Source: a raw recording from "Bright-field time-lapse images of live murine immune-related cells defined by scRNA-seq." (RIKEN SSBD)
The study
The depositors filmed single live mouse cells in bright field, then isolated each with an automated cell picker and profiled it by single-cell RNA sequencing, which gave its type. One set covers three cell lines (T cell, leukemia, hematopoietic progenitor), the other primary blood CD4+ T, CD8+ T and B cells.

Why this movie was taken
It is one of many recordings in a collection linking label-free images to sequenced cell types, not chosen for an event. The filmed cell was assigned to the T cell line; the three lines were apparently imaged as a mixture (inferred from the file name), so any other cell in view is of unknown type. Greyscale transmitted light, Nikon Ti2-E, 20x objective, one focal plane; brightness is optical contrast and depends on focus, with no reporter. 30 frames, 1 min apart, 0 to 29 min. The crop is 32 x 32 µm, enlarged from 100 to 400 pixels (0.08 µm per pixel as shown), so fine detail is limited. It appears re-centred on the cell in each frame, so travel across the dish cannot be read. No treatment or control is recorded; medium, temperature and substrate are unknown.

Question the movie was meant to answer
What do the shape, outline and internal texture of a cell of this type look like in bright field, and do they, or its contacts with any neighbour, change over 29 min?

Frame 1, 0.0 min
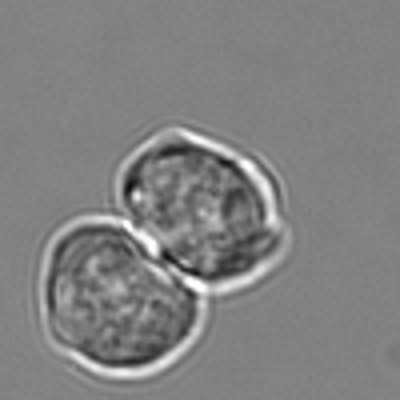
The cell at the centre of the crop, presumably the one later sequenced and assigned to the T cell line, is pressed against a neighbour of unknown type. Both are about 12-13 µm across, the size of proliferating, blast-like lymphoid cells rather than small resting lymphocytes. In such cells generally, a large nucleus fills most of the volume within a thin cytoplasm, and an actomyosin cortex under the membrane sets the outline: even tension rounds the cell, while local actin assembly or cortical weakening lets it bulge or crawl. Without a reporter, contrast comes from refractive differences and focus, so the mottled interior mixes nucleus and organelles that I cannot separate confidently.

The movie asks whether shape, texture and contact change over 29 min. At the start, both cells have continuous, sharp borders and textured interiors, with no sign of lysis. The T-line cell is polarised or deformed: it has a blunt corner on its free side and a streaked bulge at one end, possibly a lamellar protrusion or a bleb. Its neighbour is rounder and smoother. Both flatten along a shared face, which suggests adhesion, though simple crowding or a recent division could look the same. One frame cannot tell which, or whether the bulge is active.

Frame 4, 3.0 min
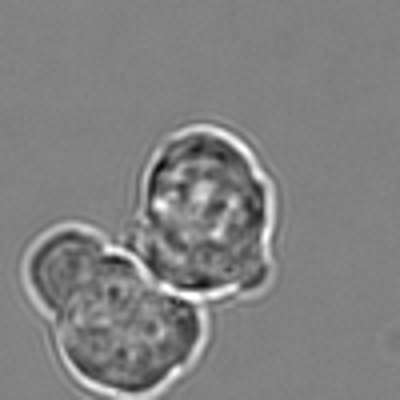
Both cells are actively remodelling their cortex, which answers the earlier question about whether the deformation was live. The T-line cell goes from oval to nearly round, then three-cornered with a small protrusion on its free end, then elongated, all within 3 min. Changes this fast fit actomyosin contraction and local protrusion rather than growth. Its original bulge shrinks to a small knob, and its corner beside the neighbour has drawn in, leaving a faint, ragged fringe, probably thin membrane or retraction fibres.

The neighbour, rounder at the start, pushes out a shoulder by 1-2 min that becomes a roughly 6 µm lobe behind a constriction. Cortical tension probably drives cytoplasm into a weaker or actin-extending region. The build-up over minutes is slow for a simple bleb, and I see no clear evidence of division.

The shared face has shortened and curved as a cleft opened at one end. The cells still touch elsewhere, which weakly favours adhesion.

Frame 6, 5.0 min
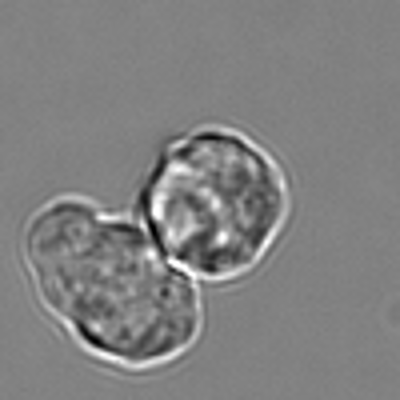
The neighbour opens the neck between its lobe and its body rather than pinching the lobe off, which makes division still less likely. At 3-4 min the lobe sits behind a clear constriction, with a smoother interior than the body. By 5 min its neck has widened along the outer side, granular texture reaches into it, and the cell is one elongated form about 15 µm long with a notch beside the T-line cell. The cortical ring at the neck probably relaxed, letting cytoplasm and organelles flow in; whether the nucleus moved, and whether the lobe is being taken back for good, cannot be read from this one minute.

The T-line cell does the opposite: its free-end knob is drawn in by 4 min, and by 5 min it is rounded, slightly faceted and about 11-12 µm across. More even cortical tension could do this. A ragged fringe at 4 min gives way to a dark edge, though focus or tilt could contribute.

The cells stay joined while the contact shifts around the T-line cell, so they slide or roll against each other, consistent with a loose, mobile adhesion.

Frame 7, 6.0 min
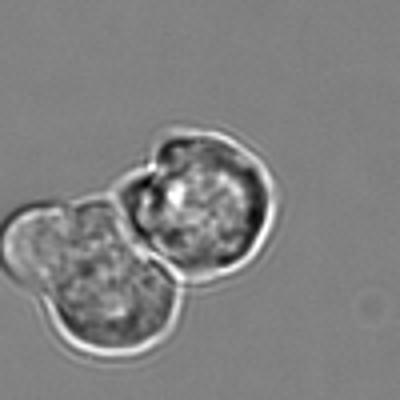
The two cells are widening their contact: the shared face lengthens from about 6 to 8-9 µm within this minute as both fill the cleft between them. The T-line cell extends a broad shoulder along the neighbour, set off from its body by a sharp notch, while the neighbour's own margin rises to meet it. Local actin-driven spreading, or cortical softening where adhesion holds the membranes together, could do this. The shoulder forms where the cell edge was dark and out of focus at 5 min, so part of it may have been a raised region settling into focus. This is closer to adhesive spreading than passive touching, but shows no specific signalling contact.

The neighbour's far end is again a smooth lobe, about 6-7 µm across, behind a constriction, so the neck that had opened a minute earlier has tightened. The cortical ring there probably tightens and relaxes repeatedly; the lobe's reversed edge contrast suggests it also tilted out of focus.

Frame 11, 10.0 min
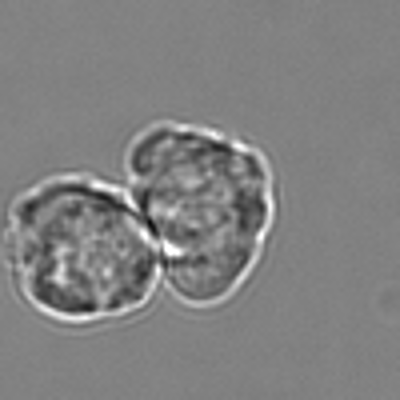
The neighbour takes back its lobe while the T-line cell builds one of its own, so both cells cycle through cortical bulging and recovery. The neighbour's neck tightens around a nearly round, smooth lobe at 7 min. The lobe shrinks to 3-4 µm at 8 min and a shallow cap at 9 min, and by 10 min only a ragged fringe remains on a rounded body. A rebuilt, contracting cortex probably pushed the contents back. Full recovery without visible fragments argues against division or apoptotic shedding. A smooth crescent also stands on the neighbour's opposite end at 8 min, and a pale round body about 4-5 µm across shows there at 9 min only; it could be a vacuole, part of the nucleus or a bulge seen end-on.

The T-line cell rounds up at 7 min, bears a thin crescent on its free side at 8 min, then by 10 min is about 15 µm long, with a smooth lobe bulging past the contact beside a notch. Cytoplasm probably flows through a locally weakened cortex, though actin-driven protrusion remains possible.

The contact persists but falls from about 8 µm at 7 min to roughly 3 µm at 9 min as a cleft reopens, so the widening was transient. The neighbour then shifts about 15° around its partner by 10 min, so the reduced contact is still mobile.

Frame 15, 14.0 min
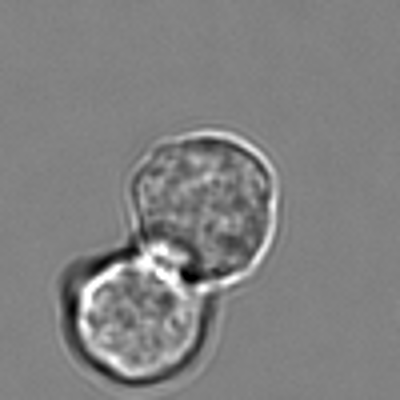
Both cells finish another round of bulging and recovery and end close to round, with the neighbour swung to a new position on the T-line cell. By 11 min the neighbour has raised a broad, smooth lobe beside the contact within a minute. That speed suits a pressure-driven bleb, which in other cells inflates in about 10-30 s and retracts over 1-2 min (PMC4632591), better than the neighbour's slower first lobe did. Its outline is angular at 12 min, notched at 13 min and round by 14 min. The T-line cell withdraws its end lobe by 12 min but goes on bulging elsewhere: a shallow, grain-free crescent about 1.5 µm deep lies on its free side at 12 min, and a shoulder about 5 µm wide stands beside the contact at 13 min. Only by 14 min is it close to round, at about 12 µm. Restored cortical contraction probably drives both recoveries.

The neighbour's edge contrast reverses progressively from 12 min while the T-line cell stays sharp, so it has probably moved out of the focal plane by lifting or tilting; its apparent size is therefore unreliable. It swings back past its earlier position, opposite to its shift just before 10 min. Most of this swing, roughly 30°, comes in the last minute without separation, supporting a mobile adhesion, though overlap obscures the contact.

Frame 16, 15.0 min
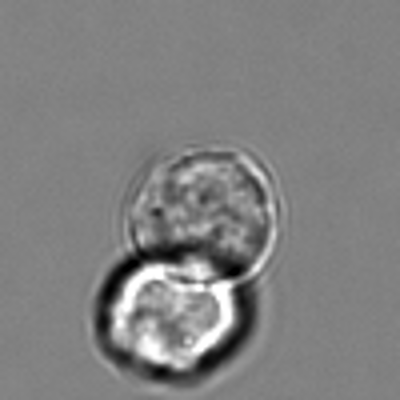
The neighbour is probably climbing partly over or under the T-line cell while staying attached. It swings about another 15° around its partner, and the distance between the two cell centres drops from roughly 10 to 8 µm. That is less than two round cells this size would need side by side, so they overlap in depth. The T-line cell's convex margin can be traced as a thin arc across the overlap. The neighbour's much broader, reversed edge supports a further shift out of focus, whether above or below. A mobile adhesion, with cortical contraction or fluid drift turning the pair, could produce this; the apparent contact length no longer measures adhesion.

The T-line cell loses its flattened flank and rounds to about 11-12 µm, consistent with more even cortical tension. Its coarser texture and fringed edge suggest a slight focus change too, so I would not infer nuclear or organelle rearrangement. The neighbour looks faceted again, but defocus makes renewed cortical deformation uncertain.

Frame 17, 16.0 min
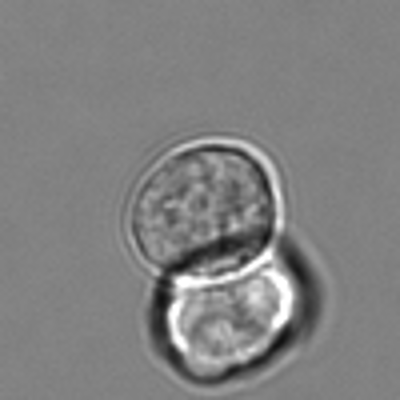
The neighbour keeps rolling around the T-line cell without letting go, swinging roughly another 30° in this minute. The centres stay about 8 µm apart and a lens-shaped overlap 2-2.5 µm deep remains, so the neighbour still lies partly over or under its partner but has climbed no further. A swing this fast fits a mobile adhesion turned by cortical contraction or fluid drift; re-centring hides which cell moves across the dish.

The T-line cell changes from nearly round to a smooth, slightly asymmetric oval about 11-12 µm across, its margin now a broad, shallow arc over the overlap. Its cortex is probably under fairly even tension, with mild flattening against the neighbour, though its brighter rim suggests a focus shift too.

The neighbour's edge is thinner and less strongly reversed on its far side, so that side may be settling back toward focus. A small bulge beside a shallow notch there suggests renewed cortical deformation. A curved interior band could be a nuclear margin or fold, but I cannot tell.

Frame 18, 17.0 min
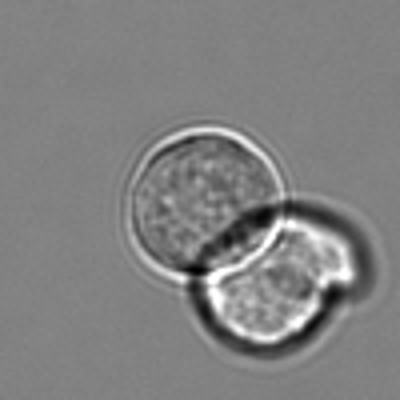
The neighbour keeps rolling around the T-line cell and raises a new lobe as it goes. It swings about another 30° while the centres stay near 8 µm apart and the lens of overlap remains, so it is neither climbing further nor letting go. A mobile adhesion still fits, though drift turning the pair is possible.

The lobe, roughly 4-5 µm across, stands on the neighbour's flank behind a sharp notch, while the small bulge of 16 min is gone and that margin is now smooth. Turning with the swing would not carry the old bulge to this site, so this is probably fresh bulging through locally weakened cortex, with the notch marking where cortex still holds, unless the neighbour also spun on its own axis. The persistent reversed edge means it is still out of focus, so the lobe's size is approximate.

The T-line cell rounds from an oval to about 12 µm across with only slight faceting, probably as cortical tension evens out.

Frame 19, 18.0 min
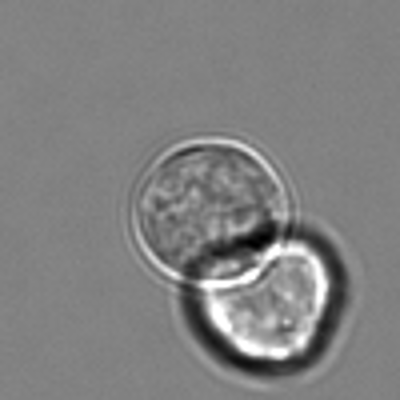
The neighbour takes back its newest lobe within a minute and slips backward around the T-line cell. The sharp notch is gone, and the flank that carried the lobe is now a smooth, nearly straight margin between a rounded shoulder beside the contact and a blunt far corner. Cortex probably reassembled under the lobe and contracted, pushing its contents back, though the shoulder could be the lobe's remnant spread along the flank. Neither a pinched-off fragment nor a cleavage furrow is visible, so this again fits reversible blebbing better than division or shedding.

The neighbour swings about 10-15° in the direction opposite to the previous minutes. The overlap itself shifts the same way, so the changed outline alone does not explain it. A contact that holds and slips under changing cortical pull would allow such a reversal; a steady one-way drift would not, though unsteady flow could. The centres stay near 8 µm apart with the lens of overlap intact, so the pair remains together without climbing further.

The T-line cell stays round at about 12 µm, consistent with even cortical tension. Its interior mottling looks more ribbon-like, but rotation or focus could do this, so I would not infer organelle rearrangement.

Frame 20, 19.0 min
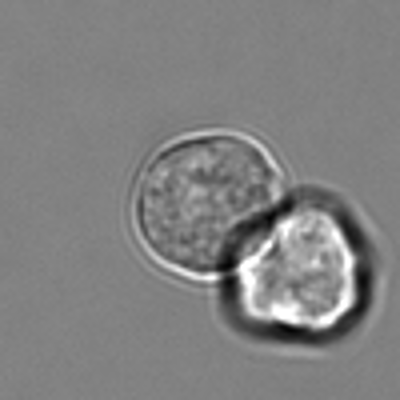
The neighbour resumes its forward roll around the T-line cell and its cortex changes from smooth to crumpled. It swings about 20-25° while the centres stay near 8.5 µm apart, so the backward step at 18 min was brief and the neighbour regains slightly more than it lost. The lens of overlap shortens and thins slightly but persists, so the two stay together and the neighbour is probably sliding partly off its partner.

The neighbour's smooth shoulder and flank give way to a many-cornered outline, with a pointed corner at one end of the contact and a thick bright patch, about 3-4 µm long, on its free margin. Uneven actomyosin contraction pulling excess membrane into folds after the last lobe was withdrawn could do this. The patch may be a fold or small bulge seen end-on, though defocus exaggerates it.

The T-line cell is no longer evenly round: its flank beside the contact flattens and ends in a slight corner, perhaps where adhesion tugs on its cortex.

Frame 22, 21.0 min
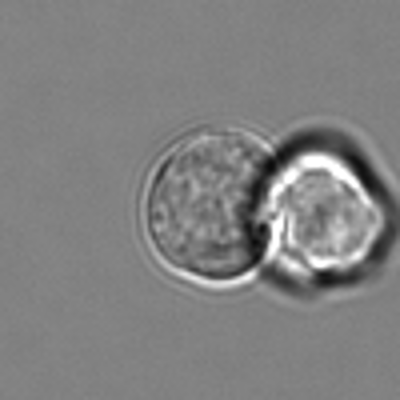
The neighbour rolls in bursts and keeps remodelling its cortex. It barely moves around the T-line cell from 19 to 20 min, then swings about 30° by 21 min. The centres stay near 9 µm apart and the margins still overlap, so the pair holds together. This stop-and-go motion fits a mobile adhesion that holds and then slips or rolls as cortical tension changes, though intermittent drift is possible.

By 20 min the neighbour smooths its free margin and loses the thick patch, which was therefore a transient fold or bulge. A shallow, smooth cap lies beside one end of the contact. By 21 min that cap is gone, its far end is pointed, and a smooth wedge bulges beside the opposite end of the contact. The inner line there could be cortex left behind as membrane lifts into a bleb, but a fold or defocused overlap could mimic it.

The T-line cell loses its slight corner and rounds to about 12 µm, so any tug from adhesion was brief.

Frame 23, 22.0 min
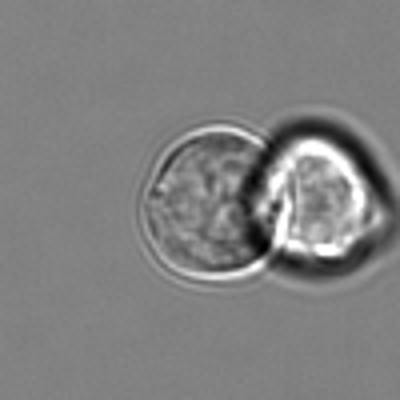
The neighbour's roll around the T-line cell nearly stalls again, with a swing of only about 5° and the centres still near 9 µm apart, while its cortex keeps remodelling. The wedge beside the contact is gone within the minute, leaving a nearly straight flank. Renewed cortical contraction probably pulled it back. At the far end, the pointed corner becomes a small cap, about 2 µm deep, with a bright band across its base and a concave flank beneath. Membrane may be lifting off the cortex there, or a corner may be pinched by uneven tension, though stronger defocus could exaggerate the band.

The thin line beside the contact outlasts the wedge and lengthens parallel to the T-line cell's margin. This weakens my reading of it as cortex left under a bleb; a fold or an optical effect of the overlap is likelier.

The T-line cell stays close to 12 µm across but gains a slight kink on its free side, perhaps the edge of a shallow new bulge.

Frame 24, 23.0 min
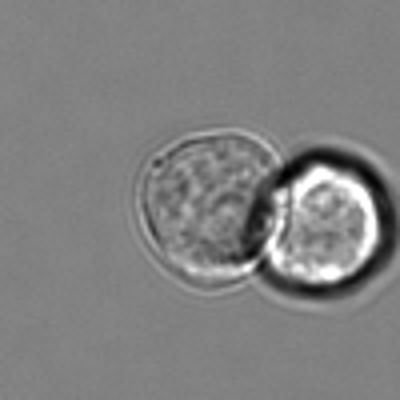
The T-line cell raises a new shallow bleb while the neighbour takes its cap back and rounds up, so the two still remodel independently. The bleb is a smooth, grain-free crescent, about 1.5 µm deep and 6-7 µm long, on the T-line cell's margin close to one end of the contact. The bright band beneath it probably marks where the cortex stayed behind as membrane lifted off, though tilt could exaggerate the gap. On the free side, well away from the crescent, a dark spot just under 1 µm across lies about 2 µm along the margin from the earlier kink. If the two are the same feature, it is a granule or small membrane fold moving along the cortex rather than the edge of a bulge.

The neighbour loses its pointed end and concave flank, becoming nearly round apart from a slight corner, as more even cortical contraction would produce. It swings back about 10°, against its earlier roll, with the centres still near 9 µm apart, so adhesion probably holds and the roll is again reversible.

The thin line inside the neighbour now curves as a continuation of the T-line cell's margin, so it is probably that cell's edge seen through the overlap rather than a fold.

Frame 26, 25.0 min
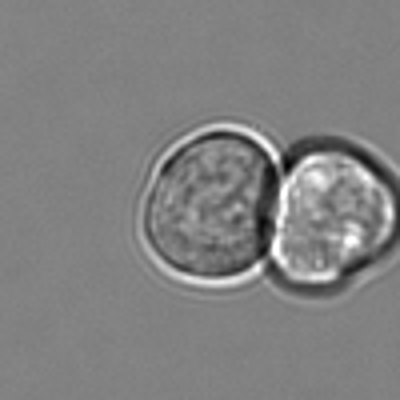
The neighbour is settling back beside the T-line cell, so their overlap gives way to a more side-by-side contact. The overlap lens narrows from about 2-2.5 to 1-1.5 µm, mostly in the second minute, while the neighbour's edge thins and its interior texture sharpens, as if it were returning toward focus. The thin internal line merges into the shared border, supporting its reading as the T-line cell's edge. The roll nearly stalls, and adhesion probably still holds along roughly 7 µm, though residual overlap makes that length uncertain.

The neighbour starts bulging near one end of the contact at 24 min, and by 25 min carries a broad lobe about 5-6 µm wide behind a notch. Its interior is finely textured, so organelles have probably flowed in through softened cortex.

The T-line cell loses its crescent within a minute, passes through a faceted outline, then rounds to about 12 µm with a slight dent on its free side, as cortical recontraction would produce.

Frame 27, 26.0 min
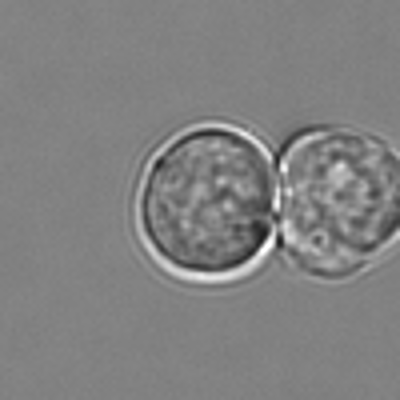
The neighbour has come off its partner and now sits beside it, so the pair meets face to face with almost no overlap. The centres are about 11 µm apart, up from 9-10 µm. The overlap lens is replaced by a thin, nearly straight border about 4-6 µm long, with clefts at both ends. Adhesion probably holds along this shorter face, though touching alone could look similar. The neighbour's broad reversed edge has become thin, confirming its return toward focus.

The neighbour's lobe persists beside the contact, broad and textured, behind a shallower notch. It holds a ring-like body about 1.5-2 µm across, probably a vesicle or droplet, which supports cytoplasm having flowed in, though sharper focus may only have revealed it. A curved line across the lobe's base could be a nuclear margin or residual cortex.

The T-line cell loses its dent and becomes nearly round, about 11-12 µm, as even cortical tension would produce. A dark wedge remains near one contact end, perhaps a shallow local indentation or focus effect.

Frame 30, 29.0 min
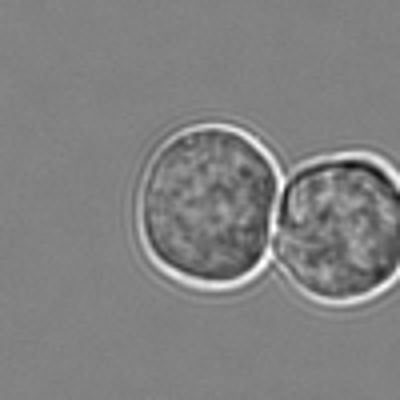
The pair ends the recording still touching, side by side and close to one focal plane. The neighbour takes in its textured lobe, passing through an angular outline at 27 min to nearly round at 28 min, as recontracting cortex would produce; its far side lies outside the crop, so bulges there would be missed. At 29 min it has a shallow dip and shoulder near the contact, probably renewed uneven tension. The ring-like body is not visible after 26 min, so I cannot tell whether it moved or left focus.

The neighbour swings back only about 10°, mostly from 27 to 28 min, with the centres still near 11 µm apart. Their shared border, about 5-6 µm long, bows slightly into the T-line cell, whose flank flattens as it becomes about 11 by 12.5 µm. Adhesion or pressure could cause this. Its dark wedge persists to 28 min, then vanishes. The neighbour carries a similar dark margin on the same side at 27-28 min, so a tilt or focus effect is likelier than a dent in either cell.

Over 29 min, both outlines and their contact remodelled repeatedly without evident division or lysis, while texture changes remained confounded by focus.

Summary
Two live lymphoid-sized cells, the T-line cell and a neighbour of unknown type, stayed in apparent contact for 29 min while both kept changing shape. Neither had a reporter; in such cells generally, actomyosin tension rounds the cell, while local cortical weakening or actin assembly lets it bulge. From 0 to 10 min both cells cycled between lobed and rounded forms: the neighbour raised and withdrew a lobe of about 6 µm, and the T-line cell had a lobe of its own by 10 min, withdrawn by 12 min. Most lobes came and went within one to a few minutes without pinching off. This fits reversible, bleb-like bulging (blebs in other cells inflate in about 10-30 s and retract over 1-2 min, PMC4632591), though one frame per minute cannot resolve inflation. The neighbour first shifted about 30° one way (4-10 min), then swung about 160° the other way (10-22 min) in bursts, with a backward step of 10-15° at 18 min. It moved out of focus from 12 min and clearly overlapped its partner from about 14 min, probably lying partly above or below. It settled back by 26 min, and the pair ended side by side and nearly round, probably held by a mobile adhesion, though drift or simple touching remain possible.

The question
The movie answers the question partly. Outline and contact are clear: the T-line cell, about 11-13 µm across when rounded, goes from angular (0 min) to elongated and lobed (10 min) to nearly round (17 min), and ends slightly oval with a flattened contact face (29 min). The contact persists but moves and changes length, from about 8 µm (7 min) to 3 µm (9 min), though overlap makes its true extent unreadable from about 14 to 25 min (17 and 22 min show this). The interior stays mottled, without a separable nucleus, and its apparent changes are confounded by focus and rotation. One cell cannot show what is typical: of three other T-line recordings, one cell stays almost round while two deform repeatedly. The unidentified neighbour offers no type comparison.

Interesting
1. The neighbour swings about 160° in bursts, with a brief reversal, without visible separation (10-22 min). A weak adhesion might hold, then slip or roll. The swing is certain; an active cause is a guess. The reversal argues against steady one-way drift, but unsteady flow remains possible, and texture is too variable to tell whether the T-line cell turned with its partner. Tracking beads would test for drift; integrin-blocking antibody or myosin inhibition would test adhesion and contraction.

2. Several bulges arise beside the contact: the T-line cell's at 10, 13 and 23 min, the neighbour's at 11, 21 and 24-25 min. Contact might weaken the adjacent cortex or squeeze cytoplasm there. Confidence is low, since other bulges form elsewhere and two T-line cells filmed without a neighbour in view also bulge, so contact is not required. Mapping bulge sites in many pairs and single cells, with F-actin and membrane reporters, would test it.

3. The T-line cell bulges less after 13 min, apart from a small crescent at 23 min, while the neighbour continues. The average unevenness of its free outline falls from about 0.34 µm (0-13 min) to 0.20 µm (14-29 min). Its cortex may have stabilised, or the cells may differ in type or condition. I am moderately sure of the T-line cell's change, not its cause. Longer filming, myosin reporters and sequencing both partners would help.

